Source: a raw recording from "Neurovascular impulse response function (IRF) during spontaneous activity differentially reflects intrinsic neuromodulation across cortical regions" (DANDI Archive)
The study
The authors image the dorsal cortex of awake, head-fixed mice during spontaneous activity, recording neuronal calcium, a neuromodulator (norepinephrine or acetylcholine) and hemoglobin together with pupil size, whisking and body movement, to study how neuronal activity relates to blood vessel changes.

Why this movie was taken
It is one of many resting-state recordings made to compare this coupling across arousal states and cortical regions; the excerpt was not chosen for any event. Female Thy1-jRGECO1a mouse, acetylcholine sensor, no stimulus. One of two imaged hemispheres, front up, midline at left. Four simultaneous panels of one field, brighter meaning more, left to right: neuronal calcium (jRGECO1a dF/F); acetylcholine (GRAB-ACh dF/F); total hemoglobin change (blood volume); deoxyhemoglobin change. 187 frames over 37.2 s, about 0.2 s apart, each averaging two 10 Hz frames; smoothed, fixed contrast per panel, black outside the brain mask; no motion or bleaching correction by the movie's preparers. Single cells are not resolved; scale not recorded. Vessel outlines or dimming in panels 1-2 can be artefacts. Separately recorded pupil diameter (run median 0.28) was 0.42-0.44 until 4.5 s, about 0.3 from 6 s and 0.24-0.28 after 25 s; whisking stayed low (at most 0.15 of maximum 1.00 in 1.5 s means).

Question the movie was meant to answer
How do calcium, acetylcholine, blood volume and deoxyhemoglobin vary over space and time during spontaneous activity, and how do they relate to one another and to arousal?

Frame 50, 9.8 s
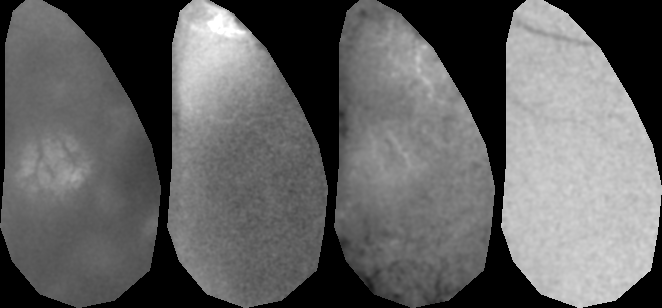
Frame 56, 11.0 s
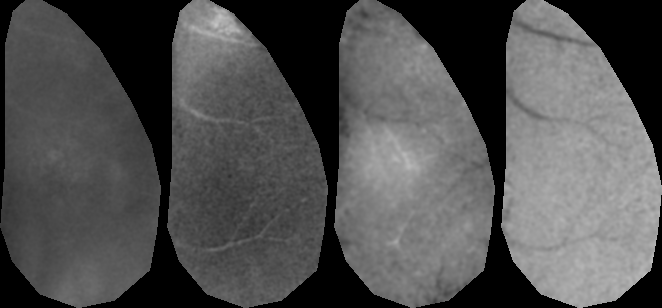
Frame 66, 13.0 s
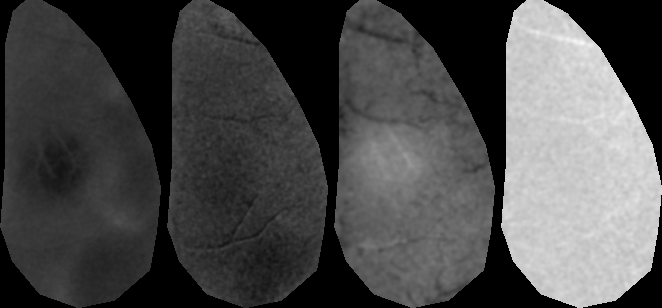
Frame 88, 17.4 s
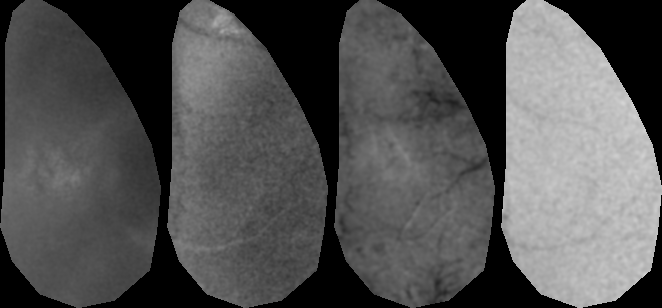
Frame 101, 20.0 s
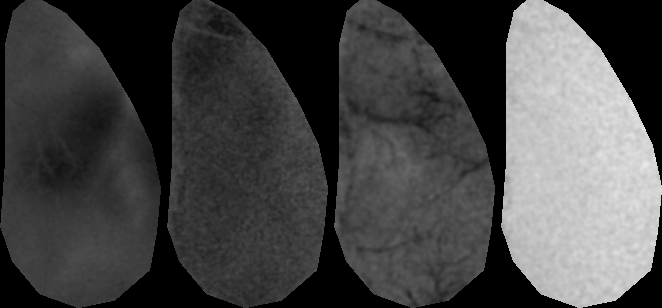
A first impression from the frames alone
Distant frontal acetylcholine surges are paired almost one-for-one with release of one sharply bordered neuronal territory. Seen: by the notes' count, fourteen of fifteen frontal surges after 9 s fall within 0.2 s of a central-medial calcium release, although the acetylcholine maximum lies well in front of that territory. Release size does not follow surge size: 18.4-18.6 s is weak, and at 32.8 s the neurons are active before the frontal surge. Inference: a shared command, such as a micro-arousal or small movement, may drive both, instead of acetylcholine opening the territory locally. The unusual part is the spatial mismatch with near-zero lag.

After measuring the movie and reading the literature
Acetylcholine pulses accompany body-area activity in resting mouse
In one resting mouse, 14 of 14 clear acetylcholine pulses, strongest at the front of the cortex, came with a burst of neuronal activity in a patch near the middle, probably because both follow small movements or moments of arousal, a link already known in general.

What would decide the cause could not be tested: movement at the time of each event, native 10 Hz lags, a sensor control and cholinergic silencing. What follows is a confirmed coincidence with an inferred cause.

The resting cortex of this mouse shows an acetylcholine pulse every one to four seconds, largest at the frontal midline, each with a calcium burst in a rounded central-medial territory. After 9 s, 14 of 14 surges (14 of 15 at a looser threshold) have a patch peak within 0.2 s, against at most 9 with shifted traces; three of 17 patch peaks lack a surge. Correlation is 0.81-0.87 in every window tried, with a lag below one frame. Averaging frames could hide a short lag, and the clip comes from the half of the run with most pupil variation, but neither creates matches between channels.

The description needs narrowing. The patch is the best match (14 of 14), but frontal calcium matches 11 and posterior 9; lateral cortex matches only 2. Size may follow size (rho 0.51, p 0.06). The 'spatial mismatch' is mainly one of amplitude: acetylcholine rises over a smooth gradient, and frontal and patch acetylcholine share r = 0.85-0.90. Removing local and field acetylcholine leaves 0.07, or 0.10-0.20 after subtracting the published 3-9% red-sensor crosstalk, so a small separate frontal relation is not excluded.

A shared movement or micro-arousal event is the best explanation, at about 75%. Binned whisking follows both signals here (rho 0.73 and 0.68) and follows acetylcholine in four of five movies with behaviour. Against it, partialling whisking leaves 0.40-0.81, and pupil does not follow the patch. Limb or trunk cortex is a guess from position.

Across the other movies, correlation exceeds all shifts in five of five, but event pairing is clear in one of five, from the same mouse. The claim of near one-for-one pairing is therefore limited to this mouse.

Little is new. The laboratory's instrument paper reports high resting calcium-acetylcholine correlation. Cholinergic axons are broadly synchronised and respond with twitches, twitches involve the whole body, prefrontal acetylcholine responds to them more than auditory cortex does, and arousal coupling is strongest in limb somatosensory cortex. The source paper could not be found. This is a clear case of an ordinary state- and movement-linked covariation.

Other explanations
1. ACh locally drives the patch: about 8%. For: local ACh correlates 0.76-0.88 depending on crosstalk. Against: no ACh lead, calcium first at 32.8 s, ACh largest where calcium is small. Needs silencing; untested.
2. A central command without movement (internal arousal event, or a frontal circuit recruiting both): about 10%. For: partial correlations after binned whisking, frontal remainder after crosstalk subtraction 0.10-0.35. Against: whisking relation. Not separable here from the best explanation at event level.
3. Optical crosstalk, 3-9% jRGECO1a in the green channel, as main cause: about 2%. Subtracting 3, 6 and 9%, and even 15%, of local calcium leaves the frontal relation at 0.84, 0.84, 0.83 and 0.82. It does inflate the in-patch ACh relation.
4. Shared hemodynamic or movement artefact: about 3%. Against: different maps, lateral calcium unrelated, sub-pixel shifts, 0.72-0.84 left after hemoglobin. For: deoxyhemoglobin steps up slightly at events, and the derivative does lower r.
5. Abnormally excitable or over-expressing patch: about 2% as cause of the pairing, more plausible for its brightness and scalloped edge; similar territory in this mouse's other movie. No expression map; untested.
6. Chance or processing: averaging two 10 Hz frames and 1 px smoothing can hide lags below 0.2 s and broaden edges, but cannot create 14 of 14 matches between separate channels. Fixed display limits clip only before 9 s in the ROIs used. The clip was drawn from the half of the run with most pupil variation, so the pairing rate may not hold for the rest of the run.

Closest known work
Nearest: PMC11177117 (opened). Same laboratory, sensors and four-channel method; states high correlation of spontaneous calcium and ACh (Fig. 2b caption, right secondary motor cortex), 'consistent with published results', and gives 3-9% crosstalk. Left over here: event-by-event matching of frontal ACh with a medial calcium patch, shown in one mouse only.
PMC11209646 (opened): voltage coupling to arousal/movement greatest in upper and lower limb somatosensory and medial frontal cortex, about zero in lateral motor cortex. Same neural map; no ACh.
PMC10238096 (opened): cholinergic axons broadly synchronised up to about 4 mm, recorded with twitches and whisking; no simultaneous population calcium map.
PMC13251989 (opened): ACh follows facial twitches, more in prefrontal than auditory cortex; photometry, no calcium.
PMC13326863 (opened): spontaneous whisker twitches belong to whole-body twitches; no ACh imaging.
PMC9991922 (opened): unrelated, opened in error. The dual-colour ACh/calcium mesoscope paper cited by PMC11177117 was searched for and not found.

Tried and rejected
Chance (circular shifts); choice of time window; crosstalk as cause of the frontal relation; image movement, repeats, clipping; hemoglobin residue; pupil bin by bin after 6 s; exclusive pairing with one territory. Corrected on checking: the unmatched loose surge is at 14.6 s, not 22.6-22.8 s. Also withdrawn: that local ACh follows the patch better than frontal ACh, since crosstalk subtraction of 6% or more reverses the order.

